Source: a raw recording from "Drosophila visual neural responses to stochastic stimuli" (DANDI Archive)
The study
The authors image neurons of the motion-detection circuit in the optic lobe of living fruit flies during visual stimulation. They alter ion channel expression in single cell types to ask how input timing sets the speed tuning of motion detection. Mi1 is one of the excitatory medulla inputs to the direction-selective T4 cells, which respond to light edges.

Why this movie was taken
It is one of many recordings, from a control female with no manipulation listed (Mi1_GC6f), serving as a comparison for altered flies. Mi1 neurons express GCaMP6f (brighter when calcium rises), imaged by two-photon at 930 nm. One greyscale fluorescence panel; scale and orientation not recorded. The clip is an excerpt (raw frames 4707-5486 of 11576), 4 raw frames averaged per movie frame, about 0.31 s apart, 0 to 59.69 s from the clip's start, assuming the stated 13 Hz (the series header says 3 Hz, taken as an error). Averaging hides faster changes. Smoothing 1 px, fixed contrast, gamma 0.9, enlarged 2x. Stored frames appear already motion-corrected, so jumps or black margins are possible; bleaching is uncorrected. The stimulus shown and its times are not stored; horizontal stripes or uniform flicker are probably stray stimulus light. The clip was not chosen for its content and may be uneventful.

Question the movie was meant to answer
How does calcium in Mi1 neurons of an unmanipulated fly vary over time during a session with visual stimuli?

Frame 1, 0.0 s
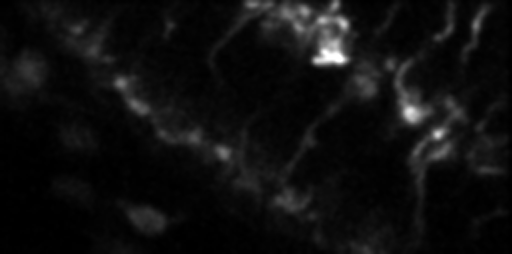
Mi1 neurons carry brightness-increase (ON) signals through the fly's medulla, with roughly one cell per visual column. From other work, each cell body sits in the cortex outside the neuropil and sends a neurite inward, with arbors mainly in layers M1, M5 and M9-M10. Light lowers glutamate release from L1. Mi1's ON response is lost when glutamate-gated chloride channels are removed from the whole fly, but survives their loss from Mi1 alone, and GABA-gated channels also contribute (PMC6845231). Released from this direct and indirect inhibition, Mi1 depolarizes, calcium enters and acetylcholine probably excites T4 dendrites in M10 (PMC5435463). T4 compares this input with differently timed neighbours, so Mi1's kinetics help set speed tuning.

Here, faint somata lie outside an oblique row of varicosities, probably Mi1 arbors in M1. Thin neurites run inward from the row to a second, parallel chain of brighter arbors, probably in M5: a tuft, a flat-edged cluster, a small bulb, a bright bulb and, beyond it, a looped arbor. GCaMP6f is dim in the somata and uneven among the arbors, but one frame cannot separate high calcium from more indicator or more membrane in focus. This frame serves as a reference, not a proven resting state.

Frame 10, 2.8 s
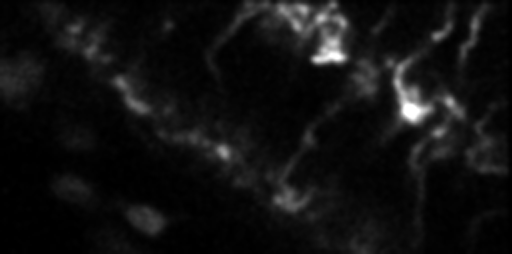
Calcium probably rises together in many Mi1 neurons, across both the row nearest the somata and the deeper chain. After a brief dip to 0.6 s, the row's upstream half and its midway varicosity brighten about 1.8-fold by 1.5-1.8 s, the bright bulb does nearly the same, and the tuft and small bulb follow more modestly. The bright bulb saturates from about 1 s, so its true peak is hidden, but its unsaturated curved neurite shows the same climb and it stays bright to 2.8 s. A widespread increase in light could do this by lifting L1-driven inhibition and letting voltage-gated channels open. A rise lasting about a second outlasts GCaMP6f's own rise time, so the drive was probably sustained or repeated, though the unknown stimulus leaves this open.

The response differs between cells. One faint soma roughly doubles while the clear soma gains only about a fifth. The varicosity on the arched neurite beyond the bulb ends dimmer than it began, and the looped arbor changes little at first. These differences argue against a simple change in illumination and fit columns receiving different light, although some tissue movement cannot be excluded.

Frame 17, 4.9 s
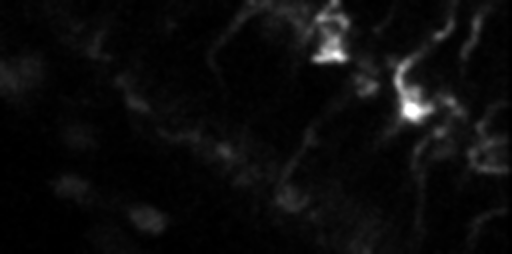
Calcium probably peaks in many Mi1 neurons at 3.1 s and then falls together, most clearly in the row of arbors nearest the somata. The row, its midway varicosity and the tuft stay fairly bright to about 4.0 s, drop steeply by 4.3 s, and by 4.9 s have lost roughly 60-75% of their peak while keeping their shape. The somata lose only about half, which argues against a uniform drop in illumination. Darkening over much of the visual field would do this: L1 releases more glutamate, Mi1 is inhibited and calcium is cleared. The steep step near 4.0-4.3 s is compatible with GCaMP6f decay, while the rest of the fall, spread over nearly 2 s, suggests that cells switch off at different times.

The bright bulb and its curved neurite hardly join in: the neurite loses about a fifth after 3.1 s and then holds steady. The looped arbor, farther along the deeper chain, does not fall either. Neighbouring columns therefore seem to be driven differently, although a small tilt of the tissue could favour one end of the chain over the other.

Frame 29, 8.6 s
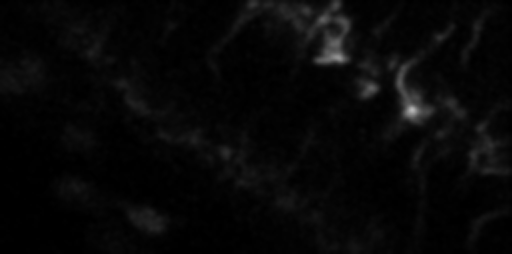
Calcium in many Mi1 neurons probably sinks to a low, rises in two brief pulses and falls again with a fast final drop. The row of arbors nearest the somata is lowest at 7.1 s, brightens at 7.4 s and again at 8.0 s, then fades sharply by 8.6 s. The bright bulb and its neurite, which held up through the previous decline, now halve between 8.0 and 8.6 s, as does the flat-edged cluster. The somata lose less, and the lobe of the small bulb nearest the row brightens slightly, so a uniform loss of illumination is unlikely.

A fall within about 0.6 s fits GCaMP6f decay after drive ends. Brief brightening then darkening over a wide field would do this, as L1-driven inhibition lifts and returns and calcium channels close. Without stimulus times this is a guess. The thin neurite running inward from the row fades to 7.1 s, partly returns and fades again in step with the arbor at its base. That is what one Mi1 axon and its arbor would do as their calcium changes together, though a shift out of focus could also contribute.

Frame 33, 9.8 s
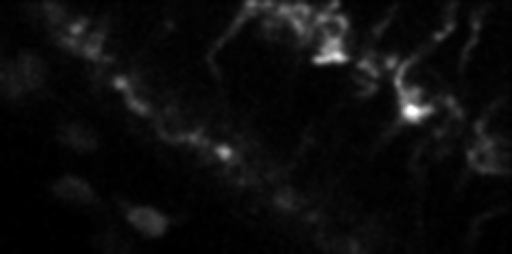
Calcium in many Mi1 neurons probably recovers together after the last fall. The row of arbors nearest the somata is lowest at 8.9 s, then brightens at each step to 9.8 s, about threefold overall and more than fourfold in its midway varicosity, keeping its beaded shape. The tuft also triples and the flat-edged cluster and bright bulb roughly double, supporting a shared drive. If light increased over a wide field, L1 would release less glutamate, letting Mi1 depolarize and calcium enter through voltage-gated channels. The rise lasts nearly 1 s, longer than GCaMP6f needs, so the drive probably builds up or arrives at different times in different columns.

The clear soma also doubles in place. Its rim gains more than its centre, as expected if calcium rises in the cytosol before it reaches the nucleus, though less indicator in the nucleus could contribute. The row nearest the somata and the deeper chain thus rise with at least two cell bodies, while the arched neurite beyond the bulb stays dim. The small bulb changes outline because one lobe brightens and the other fades. The lobes may belong to different cells, or tissue movement may have changed which is in focus.

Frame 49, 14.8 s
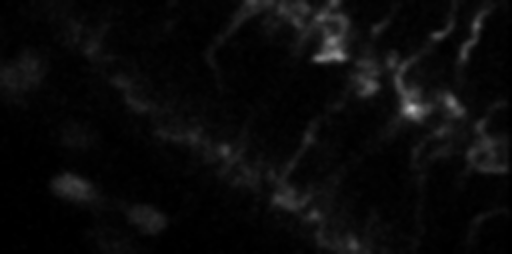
Calcium probably peaks in most of these Mi1 neurons near 10.8 s, then declines unevenly, with a clear second rise before a fast drop. The midway varicosity, tuft and flat-edged cluster are brightest at about 10.8 s and the bright bulb at 11.7 s; all are much dimmer by 13.2-13.5 s. Many arbors brighten again to 14.2 s, when the midway varicosity more than doubles, then fall sharply by 14.8 s. GCaMP6f decay alone would be smoother, so the drive probably returns briefly before it ends. Partial adaptation during maintained light could add to the first decline.

One set of structures has its own time course. A second soma, an arbor in the row, the thin neurite rising from that arbor and the small bulb it reaches all brighten from 10.5 to 11.7 s, as the clear soma begins to dim, and stay bright to 14.2 s. Arbor, neurite and bulb are continuous, so they are probably the M1 arbor, axon and M5 arbor of one Mi1 cell, perhaps with that soma. Calcium rising throughout one neuron explains their joint appearance more simply than a depth shift, which would have to favour four separate places at once.

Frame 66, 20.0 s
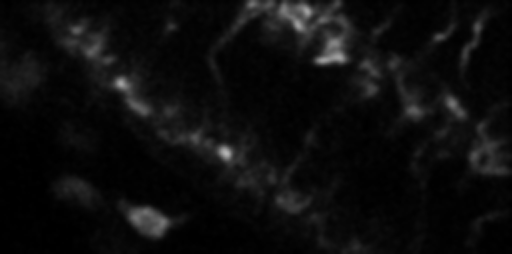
Calcium in many Mi1 neurons probably falls to a low near 18.5-18.8 s, then rises again quickly, about 10 s after the last such rise. The decline is interrupted by a brief shared brightening at 16.0 s, then the row, flat-edged cluster and bright bulb all reach their lowest levels yet. A slow, interrupted fall is far longer than GCaMP6f decay, so drive probably fades or recurs weakly. The somata dim in the same period without changing outline.

At 19.1 s the midway varicosity nearly triples, and the rest of the row, the tuft and the cluster start up with it. By 20.0 s the row is four- to fivefold brighter than at its low. The clear soma lags the arbors, then brightens about fivefold between 19.1 and 20.0 s. It stays in place, and its rim leads its dark centre, probably the nucleus, which would fit calcium reaching the cytosol first. A process beside it becomes visible at the same time. These features fit a strong rise in that cell better than a jump in depth, though a small shift cannot be excluded. The bright bulb rises only modestly, so columns do not respond alike.

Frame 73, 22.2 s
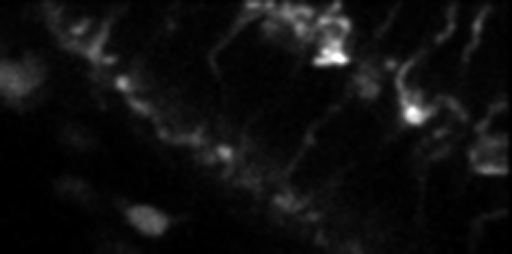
Calcium probably stays high in much of the Mi1 row while it spreads into deeper arbors one after another. The flat-edged cluster, which began rising at 19.1 s, climbs steadily by about 70% between 20.0 and 22.2 s. The bright bulb and its curved neurite stay dim until 20.9 s, then brighten at each step until the bulb saturates at 22.2 s. The tuft and row are already near their plateau, so the deeper chain appears to be recruited in sequence along the row's axis. Release from L1-driven inhibition at different times in neighbouring columns could do this, for example if a stimulus crossed the eye, but tissue tilting along the same axis could look similar.

Individual cells differ as well. The midway varicosity halves by 21.2 s and recovers by 21.8 s. The soma at the edge of the field doubles, the clear soma peaks at 20.3 s and then declines slowly, and the second soma fades. The clear soma's centre brightens relative to its rim as this happens, as slower nuclear calcium would. It keeps its position, so a change of focal plane is not needed to explain the loss of its dark centre.

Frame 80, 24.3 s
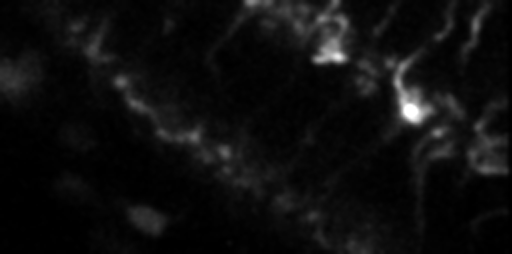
Mi1 neurons diverge here: calcium probably keeps rising in the column of the bright bulb while it falls in others. The bulb's core is saturated, but its unsaturated curved neurite brightens by nearly two-thirds between 22.2 and 24.3 s, mostly after 23.4 s. A thin process running from the bulb toward the row brightens on the same course. This suggests one Mi1 axon, with the bulb a swelling or arbor partway along it, probably in M5. The arched neurite beyond the bulb and its varicosity double and the looped arbor brightens to 23.7 s. The row's end on that side also gains, so the activity is moving toward that end of both layers.

Elsewhere calcium is probably already declining. The clear soma halves without moving, the near end of the row loses signal, and the flat-edged cluster dims from 24.0 s with its outline kept. A shared change of illumination is therefore unlikely. Columns released from L1-driven inhibition at successive times would give this pattern, as might a stimulus edge crossing the visual field. A gradual tilt of the tissue along the same axis remains the main alternative.

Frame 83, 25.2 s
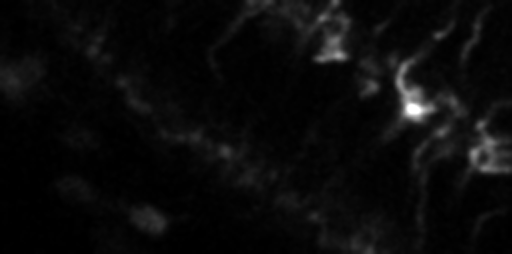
Calcium probably falls quickly across the Mi1 row, the tuft and the flat-edged cluster, about 5 s after they rose. Most of the row drops by 35-45% in a single step between 24.3 and 24.6 s and stays low. The midway varicosity loses less at first, wavers, and has fallen by about 40% at 25.2 s, as has the cluster, with its outline kept. A drop this fast fits GCaMP6f decay once L1-driven inhibition returns and calcium channels close. The clear soma changes little over the same step, having already declined, so a general loss of illumination is unlikely.

The arbors farther along the deeper chain do not follow. The looped arbor brightens by about 40%, the arched neurite holds, and the bright bulb and its curved neurite decline only slightly. Their drive may end later than that of the row, or the tissue may be tilting so that this side comes into better focus. The process running from the bulb toward the row remains bright as the row fades, supporting its assignment to the bulb's own cell and not to a neighbouring one.

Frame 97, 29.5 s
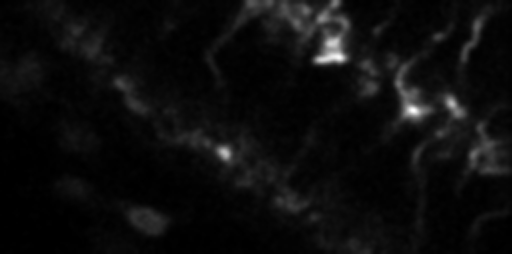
Calcium probably stays low in much of the Mi1 row for about 4 s, then rises quickly near 29.2 s, again about 10 s after the previous rise. During the low period other columns remain active. The looped arbor brightens to about 26.2 s and then loses more than half its signal by 28.9 s, the arched neurite and its varicosity peak near 27.1 s, and the bright bulb stays high to 27.4 s before fading. The flat-edged cluster brightens to 28.3 s and dips by 28.9 s. Cells along the deeper chain therefore do not share one response.

From 28.9 to 29.5 s the midway varicosity nearly triples, the cluster and a short segment beyond the bulb about double, and the row, tuft and clear soma follow. Release from L1-driven inhibition, opening calcium channels, could produce a rise within 0.6 s. The bulb and its neurite barely recover and the looped arbor stays dimmer than at 25.2 s. The repeated interval suggests an external, periodic drive, most likely the visual stimulus, though its times are unknown. The clear soma brightens in place with its rim leading again, so a return of focus is not required.

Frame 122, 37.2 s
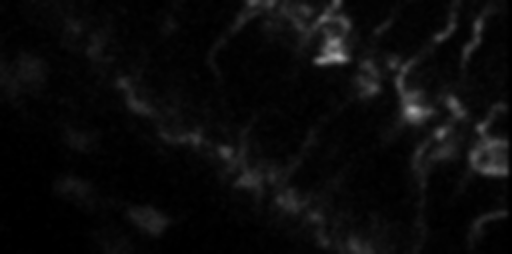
Calcium probably stays high across the Mi1 row for about 4 s, then falls sharply, as it did in the previous cycle. The midway varicosity and clear soma peak near 31.4 s. Within this high period the flat-edged cluster and bright bulb dip by 32.0-32.3 s and rebound to a peak at 33.5 s, while the clear soma is nearly steady and the midway varicosity does not rebound with them. Neither focus nor illumination easily explains that swing, which suggests that L1-driven inhibition briefly returned and lifted in some columns only.

Between 33.8 and 34.2 s the row, midway varicosity, tuft, cluster and bulb all lose roughly a quarter to two-fifths of their signal in one frame step, and most of the row keeps sinking. This is fast enough for GCaMP6f decay after drive ends and comes about 10 s after the similar drop near 24.6 s. As before, the arched neurite and its varicosity then brighten, nearly threefold by 37.2 s, and the looped arbor partly recovers. Those cells may be released later, when the row is inhibited. Because the opposite changes lie at different ends of the tissue, a recurring tilt could also contribute.

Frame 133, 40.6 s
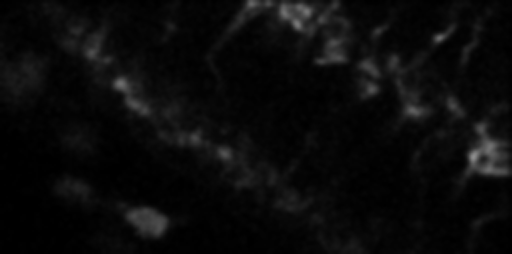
Calcium probably pulses briefly in several Mi1 arbors, fades, and then rises again in the row about 10 s after its last rise. The bright bulb, its neurite, the short segment beyond it and the flat-edged cluster brighten to 37.8 s, then lose roughly a third or more by 38.5 s. A fall within about 0.6 s fits GCaMP6f decay as L1-driven inhibition returns. The clear soma changes little. By 39.4 s the bulb and its neurite are nearly three times dimmer than at 37.8 s and do not recover in this interval.

From 39.4 to 40.3 s the row more than doubles along its near half, the tuft gains strongly and the clear soma doubles, continuing to climb to 40.6 s. Its rim again brightens more than its centre without the cell moving, as cytosolic calcium leading nuclear calcium would. The looped arbor also brightens while the arched neurite fades, and the cluster and bulb stay low. This is the fourth rise at a spacing of about 10 s, so a periodic visual drive reaching different columns with different strength or delay is likelier than tissue repeatedly returning to one depth, although the second is not excluded.

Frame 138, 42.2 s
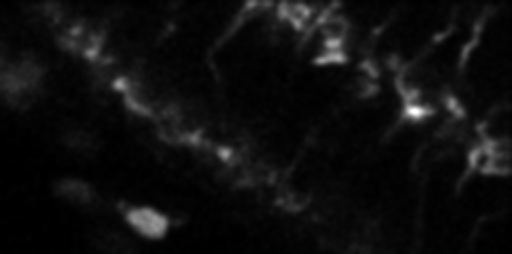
Calcium probably keeps rising in the Mi1 cell of the clear soma and in the near end of the row, while deeper arbors dip and then join strongly. At 40.9 s the flat-edged cluster, bright bulb, looped arbor, tuft and midway varicosity all dim, but the near end of the row holds or brightens. The clear soma also gains, then nearly doubles by 41.5 s and levels off, so the dip is not a loss of illumination. From 41.2 s the midway varicosity recovers, and the bulb, its curved neurite and the cluster brighten until the bulb's core saturates at 42.2 s. The bulb's total signal rises about 3.5-fold in that second.

Columns being released from L1-driven inhibition at different times would give this order, with near-end cells first and the bulb and cluster about a second later. A climb of about 1 s outlasts GCaMP6f's own rise, so drive probably persists or builds. The looped arbor gains little over its starting level. The process running from the bulb toward the row reappears as the bulb brightens, as it would if both belong to one axon and fill with calcium together.

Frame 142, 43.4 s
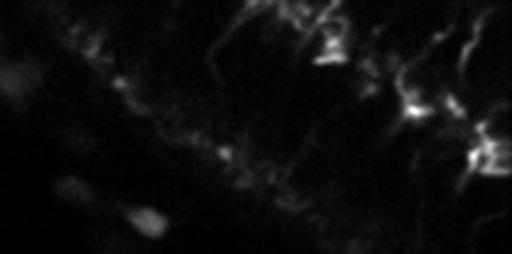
Calcium probably rises in the looped Mi1 arbor, which lagged during the previous rise, while the bright bulb dips and recovers. The loop brightens at every step from 42.2 s and has nearly doubled by 43.4 s. Over the same frames the bulb and the short segment beyond it dim to 42.8 s and then gain again. The loop and the bulb end with nearly the outlines they began with, so calcium entry is likelier than focus alone. L1-driven inhibition lifting later in the loop's column could explain the lag. The loop also reaches a higher level than at any earlier time in the clip, so its drive or excitability has grown.

The row nearest the somata fades to 43.1 s, losing about half its signal, and only the midway varicosity partly recovers. The clear soma also loses about half. It dims without moving, and its centre fades more slowly than its rim, which fits calcium clearing from the cytosol ahead of the nucleus. Calcium is therefore probably falling in these cells while it rises in the loop, and general illumination cannot account for the opposite changes. A tilt of the tissue could still add to the contrast.

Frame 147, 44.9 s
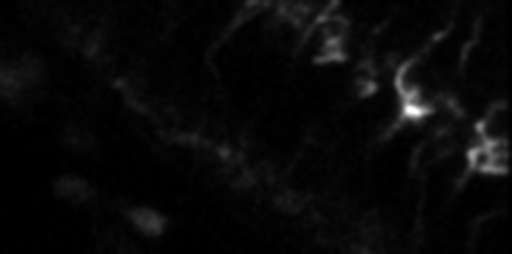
Calcium probably rises in the Mi1 neuron carrying the bright bulb, then falls across many arbors. The bulb's saturated core widens to 44.3 s and shrinks by 44.9 s. Its unsaturated curved neurite follows the same course, as L1-driven inhibition lifting and returning would produce. The row nearest the somata brightens briefly at 44.0 s, but is fading by 44.3 s while the bulb is still at its maximum, so the bulb's column peaks later than the row.

Between 44.3 and 44.9 s the row loses about 60% of its signal, and the flat-edged cluster and bulb also fall, fast enough for GCaMP6f decay after drive ends. This is about 10 s after the similar collapse near 34 s, and again follows about 5 s of raised calcium. One lobe of the small bulb brightens instead, and the looped arbor loses only part of its signal, arguing against a simple loss of illumination.

The clear soma continues to dim without moving, so its calcium is probably still clearing. The bulb's process toward the row remains visible as the bulb dims. Tissue movement may affect the thinnest neurites, but it is not needed for the shared fall.

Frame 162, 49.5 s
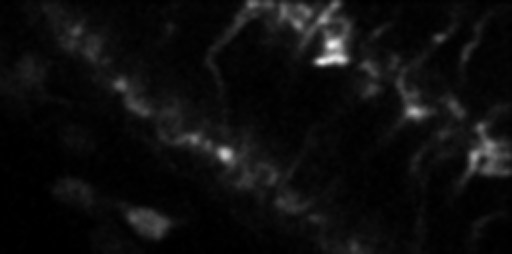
Calcium probably declines in the Mi1 neuron carrying the bright bulb, then rises sharply elsewhere, about 10 s after the last rise of the row. After a brief recovery at 45.2-45.5 s, when the looped arbor and the arched neurite also brighten, the bulb and its curved neurite fall, rebound at 48.0 s and reach a low at 49.2 s, largely keeping their outlines. The cluster and row share the 48.0 s rebound and fade again by 48.6 s, as a brief shared lifting of L1-driven inhibition might produce. The looped arbor stays comparatively bright while the row is dark, so lost illumination is unlikely.

Between 48.9 and 49.5 s the midway varicosity brightens almost fivefold, the cluster and tuft about threefold, and the clear soma about threefold with its rim leading its centre. The soma does not move, so calcium entry in that cell explains its change better than a return of focus. The bulb only partly recovers and its neurite stays faint, so these arbors do not share one response. The recurrence of this fast rise at intervals of about 10 s makes a periodic drive, probably visual, the simplest explanation.

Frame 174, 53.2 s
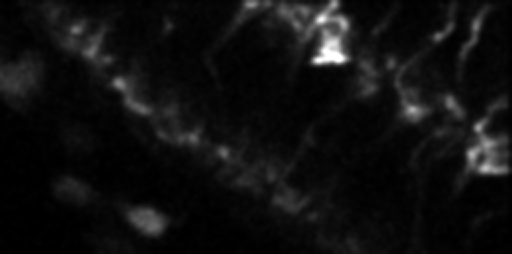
Calcium probably stays high through this interval in the cell of the clear soma, much of the row and the flat-edged cluster. The clear soma doubles from 49.5 s, holds near its peak from 50.2 to 52.0 s, then declines. It keeps its position, so this is probably sustained calcium entry. The second soma peaks briefly at 50.2 s and the edge soma climbs to 53.2 s. The cluster's bright core expands and saturates, hiding its true peak. The midway varicosity behaves differently: it loses more than half its flare by 50.8 s and regains only part at 52.0 s. Sustained release from L1-driven inhibition in some columns, and a transient response in others, could explain this split.

The row brightens at 52.0 s, weakens by 52.6 s and recovers by 53.2 s, while the cluster dips only slightly, so brief shared fluctuations ride on the plateau. The bright bulb and its neurite remain low throughout. The thin process that now links the row to the small bulb is separate from the fainter one that runs from the bright bulb toward the row, so each bulb probably has its own axon.

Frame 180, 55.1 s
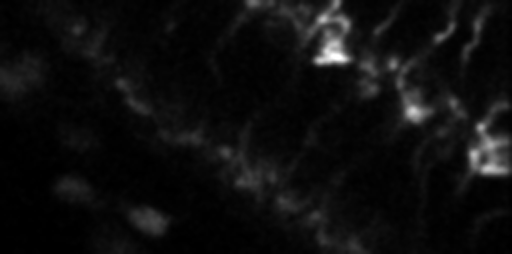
Calcium probably rises late in the Mi1 neuron carrying the bright bulb while it falls across the near half of the row. The bulb changes little until 54.2 s, then brightens to 54.8 s and eases slightly by 55.1 s, with its curved neurite following. The short segment beyond the bulb is bright from 53.8 s and fades after 54.5 s, and the small bulb peaks at 54.2 s, so neighbouring arbors do not rise in unison and general illumination does not explain them. Release from L1-driven inhibition at successive times could open calcium channels in this order.

The near end of the row loses more than half its signal by 55.1 s, and the clear soma about 40%, without moving. The row's opposite end instead brightens by about two-thirds to 54.8 s. Calcium thus falls first in the cells nearest the tuft while those on the bulb's side are still active, much as at 24 and 44 s. The same direction of change in both layers fits a stimulus moving across columns or ending at different times in them. A gradual tilt of the tissue could mimic it and remains the alternative.

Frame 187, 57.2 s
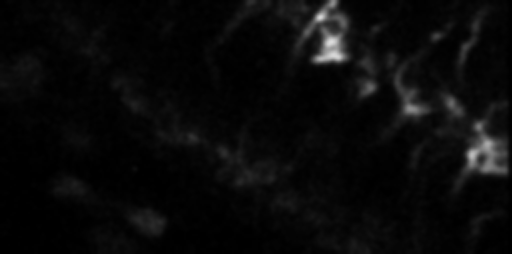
Calcium probably dips, recovers in some Mi1 arbors and falls again within about 2 s. The row nearest the somata halves by 55.7 s and the bright bulb loses about 40%; the flat-edged cluster loses less. The cluster then overshoots its starting level by 56.6 s. The midway varicosity climbs back by 56.9 s, when the bulb and the short segment beyond it also rebound, but the near end of the row never recovers. By 57.2 s the cluster, row and bulb fade together. The clear soma does not share the rebound and continues a slow decline, so a general change in illumination explains it poorly. L1-driven inhibition returning, lifting and returning again could produce this sequence, with columns slightly out of step. The last drop is fast but compatible with GCaMP6f decay.

The looped arbor stays bright throughout, which further separates its column from the rest. The bulb's faint process toward the row stays visible, again favouring a swelling along an axon without proving it. Small shifts in depth may account for changes in the thinnest neurites, but the dip and rebound in the larger arbors leave their outlines largely intact.

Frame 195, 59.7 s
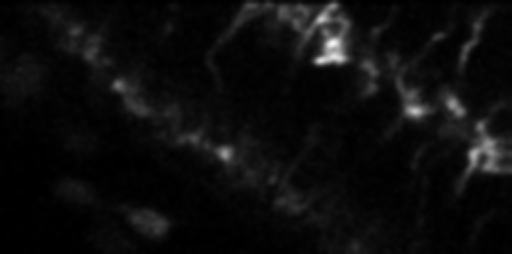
Calcium probably reaches a low in the Mi1 row and in the neuron carrying the bright bulb, then rises quickly again, about 10 s after the previous rise. The row is faint from 57.2 s and the bulb sinks, unevenly, to its low at 58.8-59.1 s. By 59.4 s the midway varicosity doubles, and by 59.7 s the near half of the row has more than doubled and the bulb and the short segment beyond it have nearly or more than doubled too. Release from L1-driven inhibition in several columns could open calcium channels this fast. The clear soma also doubles by 59.7 s without moving, as it did at the start of earlier rises.

Not every arbor joins. The flat-edged cluster holds fairly steady and the looped arbor, brightest at 59.1 s, loses over a quarter by 59.7 s, so general illumination is an unlikely cause. A thin neurite between row and deeper chain reappears as the row brightens, which calcium filling the axon could explain without a change of depth. The clip thus ends at the onset of another cycle. It supports periodic, column-specific Mi1 calcium, but without stimulus times it cannot establish light responses.

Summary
Mi1 neurons relay ON signals through the medulla. From other work, light reduces glutamate release from L1, lifting inhibition that involves glutamate-gated and GABA-gated chloride channels (PMC6845231); Mi1 then depolarizes, calcium enters and acetylcholine excites T4. GCaMP6f reports the calcium, not the input that caused it.

Here, calcium probably rose and fell in a repeating cycle of about 10 s. The row of arbors nearest the somata, probably in M1, the deeper tuft and several somata were high at the start, fell near 4 s, and rose again near 9, 19, 29, 40, 49 and 59 s. Each later high period lasted about 5 s, ending near 14.5, 24.6, 34, 44.6 and 55 s. In the near half of the row the high phase averaged two to four times the low phase. Shorter fluctuations, about 0.3-2 s, rode on the cycle. Arbors farther along the deeper chain, probably in M5, were often later: the bright bulb peaked on average 2-3 s after the row, and the arched neurite rose mostly as the row fell. More slowly, the looped arbor became about three times brighter over the minute while the bright bulb lost more than half its signal.

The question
The movie answers in good part. Mi1 calcium in this unmanipulated fly varied repeatedly, with a period close to 10 s that was strongest in the row, tuft and somata. Movement is an unlikely main cause for the somata: the clear soma changed up to eightfold overall while staying in place. A periodic visual stimulus is the likeliest drive, since Mi1 is visual and 5 s flashes are used to drive it in other work (PMC6845231), but the stimulus is not recorded. A second control fly showed a similar alternation in a soma, both arbor layers and the deep terminals for about 25 s, while another fluctuated irregularly and a third barely changed, so the pattern probably depends on what was shown.

Columns did not respond alike, as in the cluster-and-bulb swing at 32.0-33.5 s beside a steady soma and the loop's gain at 42.2-43.4 s. Without stimulus times, light responses cannot be identified. Saturation of the bulb and cluster, averaging and some movement prevent reliable amplitudes or fast kinetics.

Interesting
1. An arbor in the row, the thin neurite rising from it and the small bulb it reaches brightened together. So did the bright bulb, its curved neurite and its process toward the row, on a different time course. Each set is probably one Mi1 cell crossing M1 and M5, so calcium seems shared along a cell and different between cells. I am fairly confident. Sparse labelling of single Mi1 cells would test it.

2. In the clear soma, the rim brightened before the centre at each strong rise, and the centre stayed relatively bright during the falls. Calcium may reach and leave the nucleus more slowly than the cytosol, though a small recurring depth shift could contribute. Confidence is moderate. A nuclear and a cytosolic indicator in the same cell, with a calcium-insensitive marker, would test it.

3. The timing of the peaks shifted gradually along both arbor layers, earliest near the tuft and latest beyond the bright bulb. This may reflect a stimulus crossing columns or slow tilting of the tissue. I am sure of the order, unsure of its cause. Recording the stimulus and mapping receptive fields while tracking depth would separate these.

